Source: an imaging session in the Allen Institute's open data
# A motor cortex neuron that grew more active between trials, among cells sensitive to where the mouse drank

A thirsty mouse could earn water through the activity of one neuron in its motor cortex. About five minutes into the session that neuron changed, but at the wrong moment. Its activity during trials, when it could move the water spout, showed no lasting gain. It began to burst about four seconds after most rewards, and two seconds after a blue light came on, when bursts earned nothing and delayed the next trial.

The other recorded cells were mostly active during drinking, and in surprising detail. On some trials the spout stopped about 0.7 mm closer to the mouth than on others. The mouse then drank differently, and the balance of active cells changed so much that the spout's position could be read from them on 107 of 109 rewards.

## The circuit and the task

Layer 2/3 of motor cortex is a network of interconnected excitatory neurons, held in check by local inhibitory cells. It combines sensory and thalamic input and passes its activity to the deeper cells that project to the brainstem and spinal cord. A brain–computer interface lets the experimenter decide which of these neurons matters for behaviour, and then ask whether the brain can find it.

Daie and colleagues (2026, bioRxiv preprint) describe the usual outcome of this task. The chosen cell, called the conditioned neuron, roughly doubles its response within 40 trials, while most surrounding cells change little. The gain is concentrated in the last second before reward, but lingers afterwards and lengthens the pause between trials by about a second.

Here, 21 hand-picked cells were followed 125 µm below the surface of primary motor cortex, in upper layer 2/3, in a five-month-old male mouse. Its excitatory neurons made the calcium indicator GCaMP6s, which brightens when a cell fires. Activity is given as the percentage rise above baseline fluorescence, and a "burst" means a calcium transient exceeding 60%. The cells were watched for nearly four minutes at rest and then for 112 trials over 24 minutes.

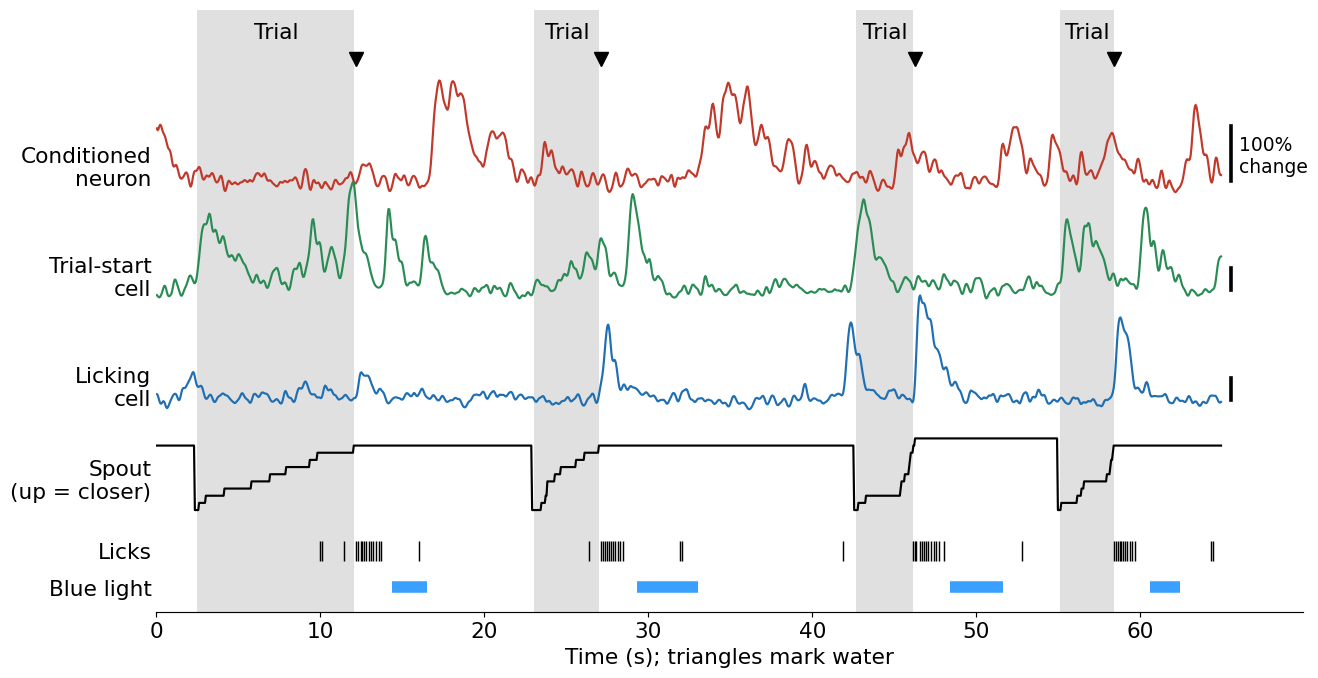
The figure shows four consecutive trials from the middle of the session. Each began with the spout withdrawing and a tone sounding. Whenever the conditioned neuron's fluorescence exceeded a threshold, the spout stepped closer. If it made nine steps, about 6 mm, within ten seconds, the next lick released water. After a pause of several seconds, a new trial could start once the neuron had stayed below threshold for half a second. The threshold was fixed for the first 105 trials, which are the basis for comparisons of early and late performance.

This session had an extra ingredient. A blue light came on about two seconds after every reward, or immediately after a miss, and lasted one to four seconds. The protocol calls it photostimulation, and the mouse had received two brain injections of unrecorded material, but the records do not say whether it drove any neurons or was only a masking flash. Everything below comes from this one session in one mouse, unless another source is named.

## The conditioned neuron gained a burst that earned nothing

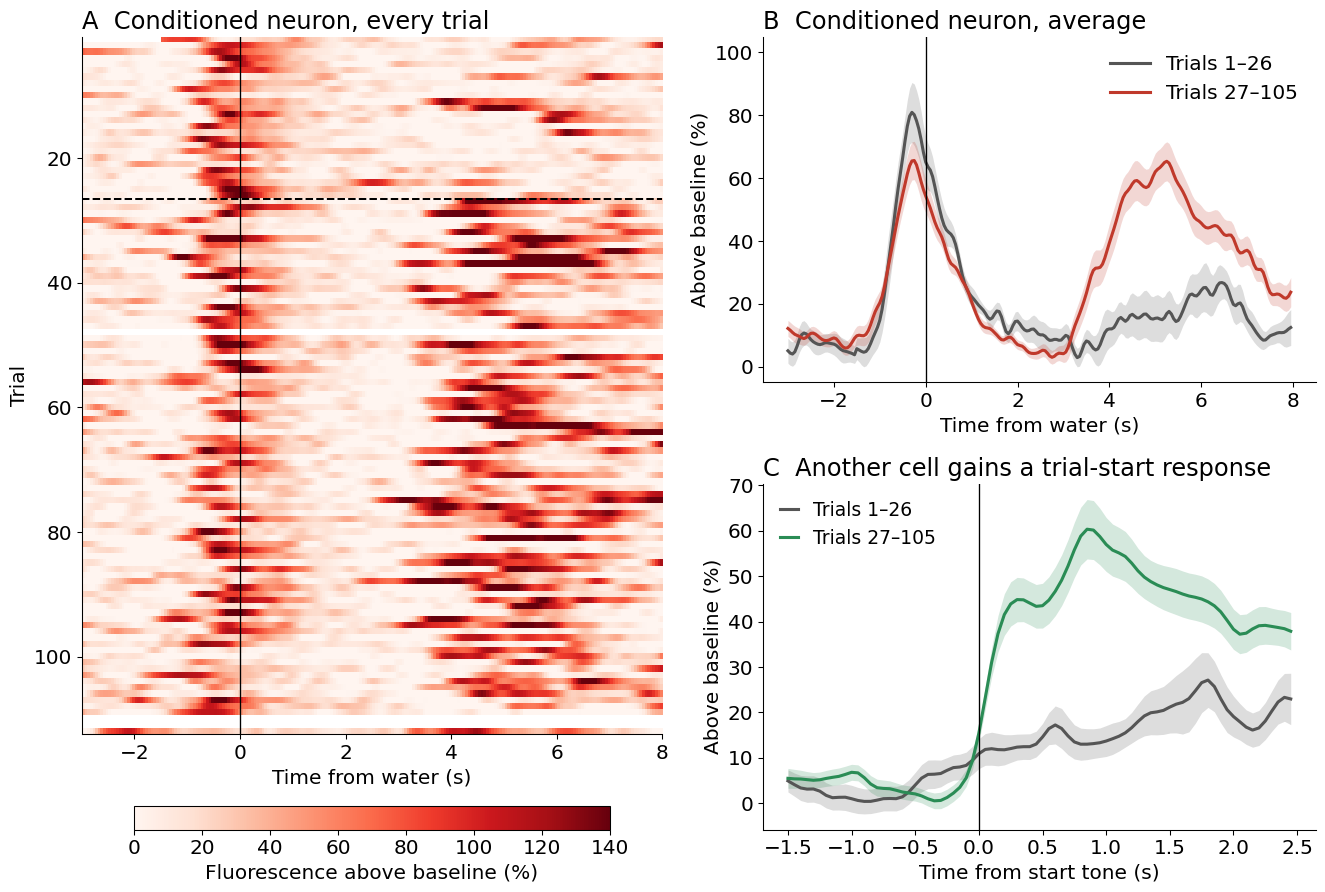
The neuron has two bands of activity around reward (panel A). The first, just before the water, is expected from the task, because the neuron's activity is what brings the spout. This band did not grow. Activity in the last second of the approach averaged 54% in the first 26 trials and 47% afterwards. Over the whole trial it averaged 24% and then 20%. Neither difference was reliable.

The second band was new, and separated from the first by a quiet gap. From 3.5 to 6 seconds after the water, activity rose from 15% in the first 26 trials to 51% afterwards (panel B). A burst appeared at about this delay after 7 of the first 26 rewards and after 59 of the next 78. At rest, a window of the same length held a burst 34% of the time, so the later rate was more than twice the resting level.

The change looked more like a step than a ramp. Its best estimate is trial 27, with a plausible range of 23 to 40, and shuffled trial orders almost never produced a step as large (p < 0.001). There was no further growth after it. The neuron had begun with 10.5 bursts per minute inside trials and 2.7 between them. It now produced 7.5 inside and 9.4 between, against 7.4 at rest.

This was costly. The extra wait for the neuron to fall quiet grew from an average of 0.6 to 2.0 seconds per trial. That was the largest contributor to a fall in income from 5.3 to 4.4 rewards per minute.

A general brightening cannot explain the new burst. While this cell gained 36 percentage points, no other gained more than 6 in the same window, and three drinking cells lost 26 to 42. Nor is it likely that the cell drifted into better focus, since its bursts before reward did not grow. The step also remained after allowing for measured brain motion.

One guess is that reward strengthened the neuron's inputs, or a behaviour that drives it, without tying that drive to the tone. The extra activity would then emerge whenever the circuit allowed it.

## The neuron fell quiet when the mouse licked

From 0.8 to 3 seconds after the water, while the mouse drank and just afterwards, the conditioned neuron produced a burst on only 1 of 109 rewards. At its resting rate it would have done so on about a quarter of them.

The mouse also licked the empty spout between trials, and these dry licks went with a similar dip. In the later part of the session, activity about a second after a dry bout began was 23%. At the same delay from reward on other trials it was 42% (60 bouts, p < 0.001). The dip therefore does not require water.

The late burst typically began 4.1 seconds after the water and 2.5 seconds after the last drinking lick. Trials with more licks had less of this late activity (rank correlation about −0.5). A simple reading is that licking suppresses this neuron, perhaps through local inhibitory cells or withdrawal of excitation, and that it fires once the mouth has settled. Movement is known to suppress some motor cortex neurons while exciting others, as Schiemann and colleagues (2015, Cell Reports) showed in layer 5.

Release from licking is probably not the whole account. Burst onset followed the end of drinking only loosely (correlation 0.35). Dry licking did decline over the session, but even in pauses with no dry licks, activity rose from 16% early (only five trials) to 59% late (41 trials).

The blue light is the main unresolved rival. The burst was not simply a rebound from the light going off, since 58% of timed bursts began while it was still on. The light's faint leak into the images also showed no change at trial 27. But the light always came on at the same delay after water, so a slow response to it, or plasticity induced by it, cannot be separated from an effect of reward. The three misses had light without water. One was followed by clear activity and two were not, which settles nothing.

## Two other cells changed at about the same time

Four of the other 20 cells responded clearly at the start of a trial, the strongest by 67%. Spout withdrawal preceded the tone by only 0.18 seconds, so the trigger could be sound, touch or the mouse's own reaction. The conditioned neuron had no such response (2%), but in the published task it is deliberately chosen to have little.

One of the four acquired most of its response during the session (panel C above). It rose by 11% at trial start in the first 26 trials and by 46% afterwards, with the best-fitting step at trial 30. Another cell's activity after reward rose from 13% to 39% at about trial 31. Both timings are uncertain by about ten trials, and changes also came at other times. One trial-start cell lost most of its response within the first dozen trials, the strongest licking cell became quieter between trials at about trial 10, and the strongest trial-start cell lost its response at about trial 90.

The three increases near trial 30 may share a cause, since a change in posture, strategy or arousal would alter the input to many cells together. They could also be a coincidence. The size of the late burst did not predict the newly responsive cell's reaction to the next trial start (correlation 0.10), and body movement and pupil size were not available.

## Near-perfect success needed little control

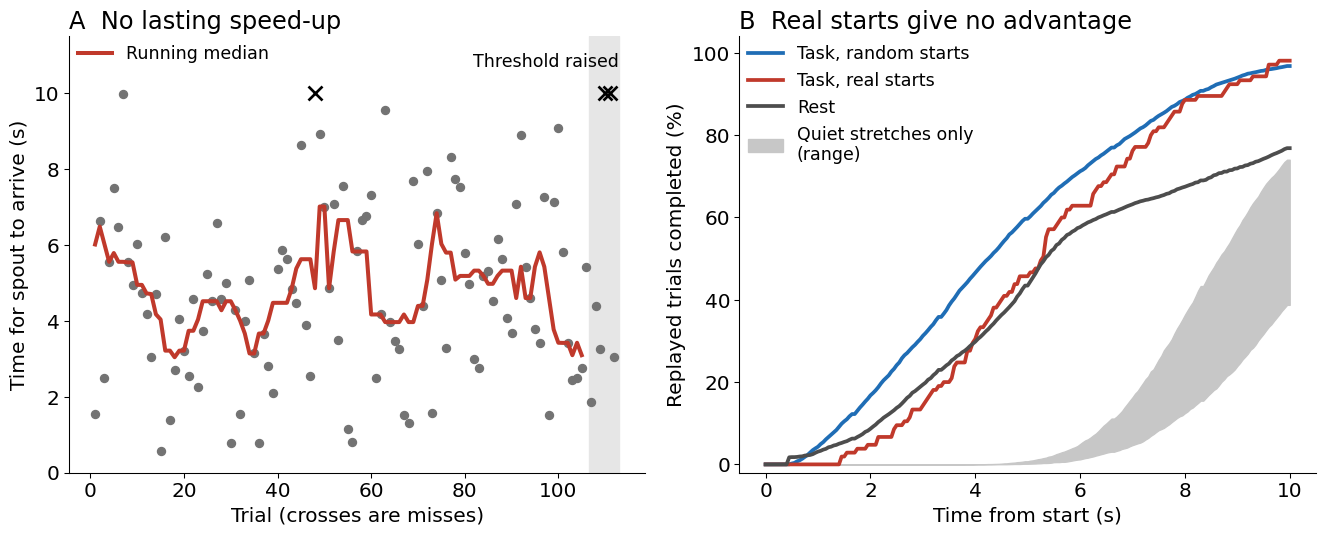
The mouse succeeded on 104 of the first 105 trials, but it made no lasting gain in speed (panel A). The spout's median travel time was 5.8 seconds in the first ten trials, 3.9 seconds in trials 11 to 40, and 5.1 seconds thereafter. The early improvement resembles the published learning curve, which covers only 40 trials, and may have been real. Across the session there was no trend.

The rule linking fluorescence to spout movement can be replayed on any stretch of the neuron's activity. Replayed from the real trial starts, it reproduces the real travel times to within a few tenths of a second on a typical trial. Replayed on the resting period, before the task began, it completes 77% of trials. Started at random moments during the task, it completes 97% (panel B).

Real trial starts were in fact worse than random ones, by about 0.7 seconds on average (p < 0.001). Random starts that had to follow a quiet half second, as real ones did, were no slower. The disadvantage arose only after the late burst appeared. Had those later trials started 3.5 seconds after the previous reward, the median one would have been over in 1.8 seconds.

The threshold sat within reach of the measurement noise. About 45% of the spout's steps occurred with the neuron near baseline, and 29 of the 104 successes, including the first in the opening figure, came without any burst. Fluorescence from the quietest quarter to half of the session, mostly noise with perhaps a few isolated spikes, would complete roughly 40 to 75% of trials. Bursts mainly saved time: the median trial took 4.2 seconds with one and 6.2 without. When the threshold was raised for the last six trials, the mouse missed two.

So easy a task may be why the early improvement did not last. Reward came almost whatever the circuit did, so it said little about which activity had been right.

## Drinking recruited most of the other cells, in sequence

Sixteen of the other 20 cells became more active in the two seconds after water. The weakest of these responses may include light from surrounding axons and dendrites, but the strong ones had distinct time courses. Seven highly reliable cells reached half their peak within 0.2 seconds of the rewarded lick and peaked at 0.2 to 0.6 seconds. Others peaked at about 0.9, 1.5 and 1.9 seconds, covering the drinking bout and its end.

The two strongest were nearly silent at rest. They spent 11–14% of the task at more than twice their baseline brightness, against 0.2–0.3% of the rest period. Their correlation rose from 0.25 at rest to 0.90 in the task, and they could be two parts of one neuron.

Much of this apparent reward activity is probably about the mouth. At least six cells also responded during 98 dry bouts between trials. The strongest rose by 75% for dry bouts, which typically had just two licks, and by 241% for rewarded ones. Some cells needed more: one rose by 73% with water and by 1% without. It could signal water, swallowing or simply sustained licking.

The conditioned neuron stood apart, perhaps partly because of how it was chosen. Its average correlation with the other cells was −0.04, the lowest of all 21, while the others averaged 0.19 among themselves.

## Less than a millimetre changed which cells led

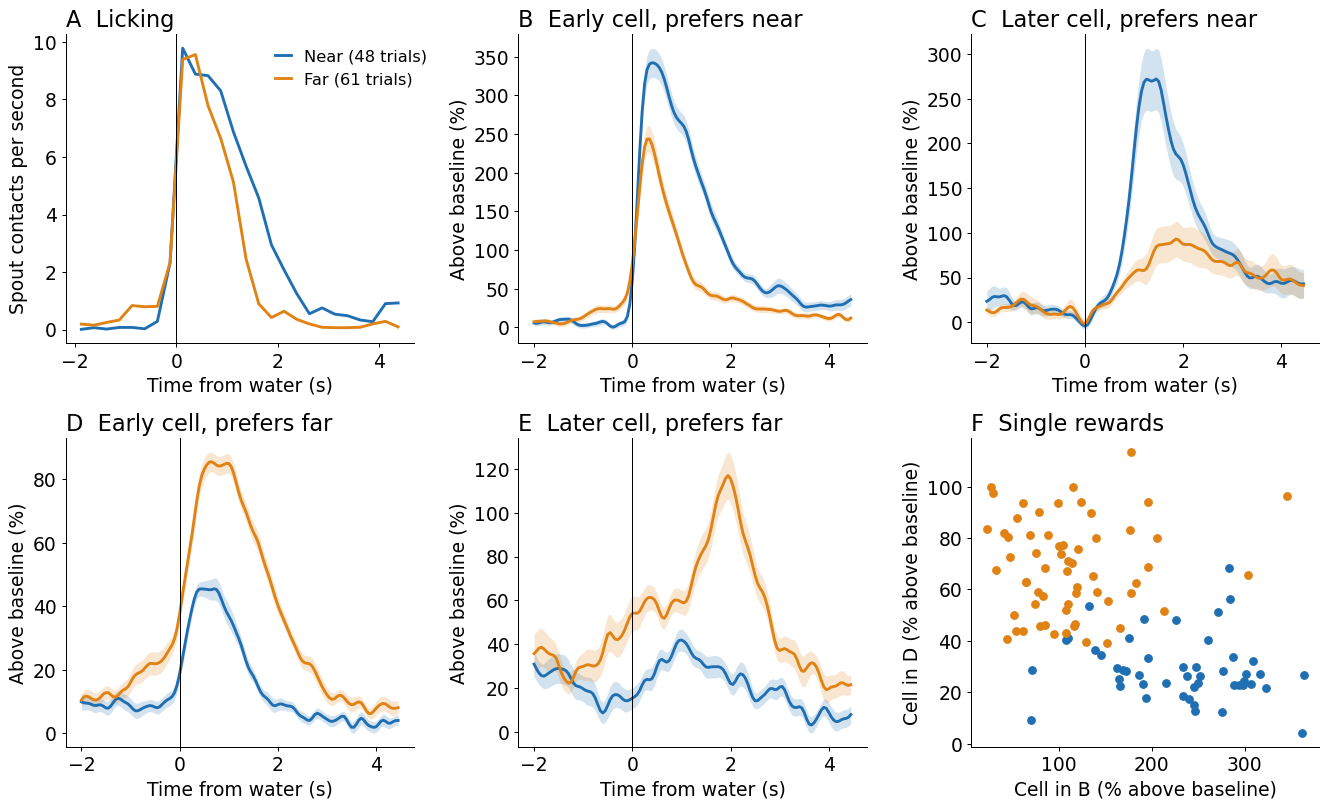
The spout could keep moving in the brief interval between arriving and being licked. On 61 rewards it stopped after nine steps ("far"). On 48 it took at least one more, which should have left it 0.7 to 0.8 mm closer ("near"). The valve opened for the same time in both cases, and the licking rhythm was similar, about eight per second. At the near spout each tongue contact lasted longer, 60 against 49 milliseconds, and a typical bout had 14 contacts rather than 11 (panel A). The licks alone identified the position on 87% of rewards.

Thirteen of the 20 cells distinguished the two positions. Five preferred near and eight preferred far. Over the two seconds after water, the strongest near cell averaged 229% at the near spout and 111% at the far one (panel B). The most reliable far cell averaged 29% and 68% (panel D). Later cells in the sequence split as well (panels C and E). Two cells separated most single rewards (panel F), and the 20 together identified the position on 98% of held-out rewards, where chance gave about 50% and never more than 65%.

Position was not assigned at random. A strong burst in the conditioned neuron made overshoot more likely, and slow approaches drew more early licks. Activity in the second before the water already predicted the position on 69% of trials. Yet twelve of the thirteen cells kept their preference after allowing for burst size, approach speed, early licking, time in the session and brain motion. At least ten kept it after also allowing for the number of licks. Opposite preferences argue against a simple rise in arousal.

The spout stayed in place until the next trial, so dry licks give a separate test. The most reliable far cell kept its preference, rising by 36% for dry licks at the far spout and 5% at the near one. The near cells showed no reliable preference for near during these brief bouts, so their tuning may depend on drinking itself.

Neurons in the tongue and jaw region of motor cortex are known to encode lick direction (Mayrhofer and colleagues, 2019, Neuron). Here, far cells may accompany a longer tongue extension, and near cells a fuller contact. Bracing of the body is also possible, since the brain sat slightly differently in depth at the two positions. So is whisker touch, since the spout in the published task carries a pole that the whiskers feel. These are guesses, and the recording cannot separate motor commands from touch.

## Little carried over from one trial to the next

Neither the previous spout position nor the time since the last reward had a dependable effect on the drinking response of any of the 20 cells. The size of the conditioned neuron's late burst did not predict the next trial's travel time (correlation 0.00), so it shows no sign of being useful preparation.

Slower changes did occur. One cell's response at the far spout averaged 141% from trial 31 to 55, against 40% before and after. From the first third of the session to the last, the most reliable far cell declined from 83% to 61% at the far spout, while one near cell grew from 80% to 109% at the near spout. About half of that growth reflects a baseline that dimmed by a seventh. There was no general fading of the kind that satiety might produce, and all thirteen position preferences had the same direction in both halves of the session.

A plausible explanation is that these cells are driven afresh by each movement and its sensory consequences. Their distinction between two ways of drinking held throughout, while the conditioned neuron's one lasting gain fell in the pause between trials.

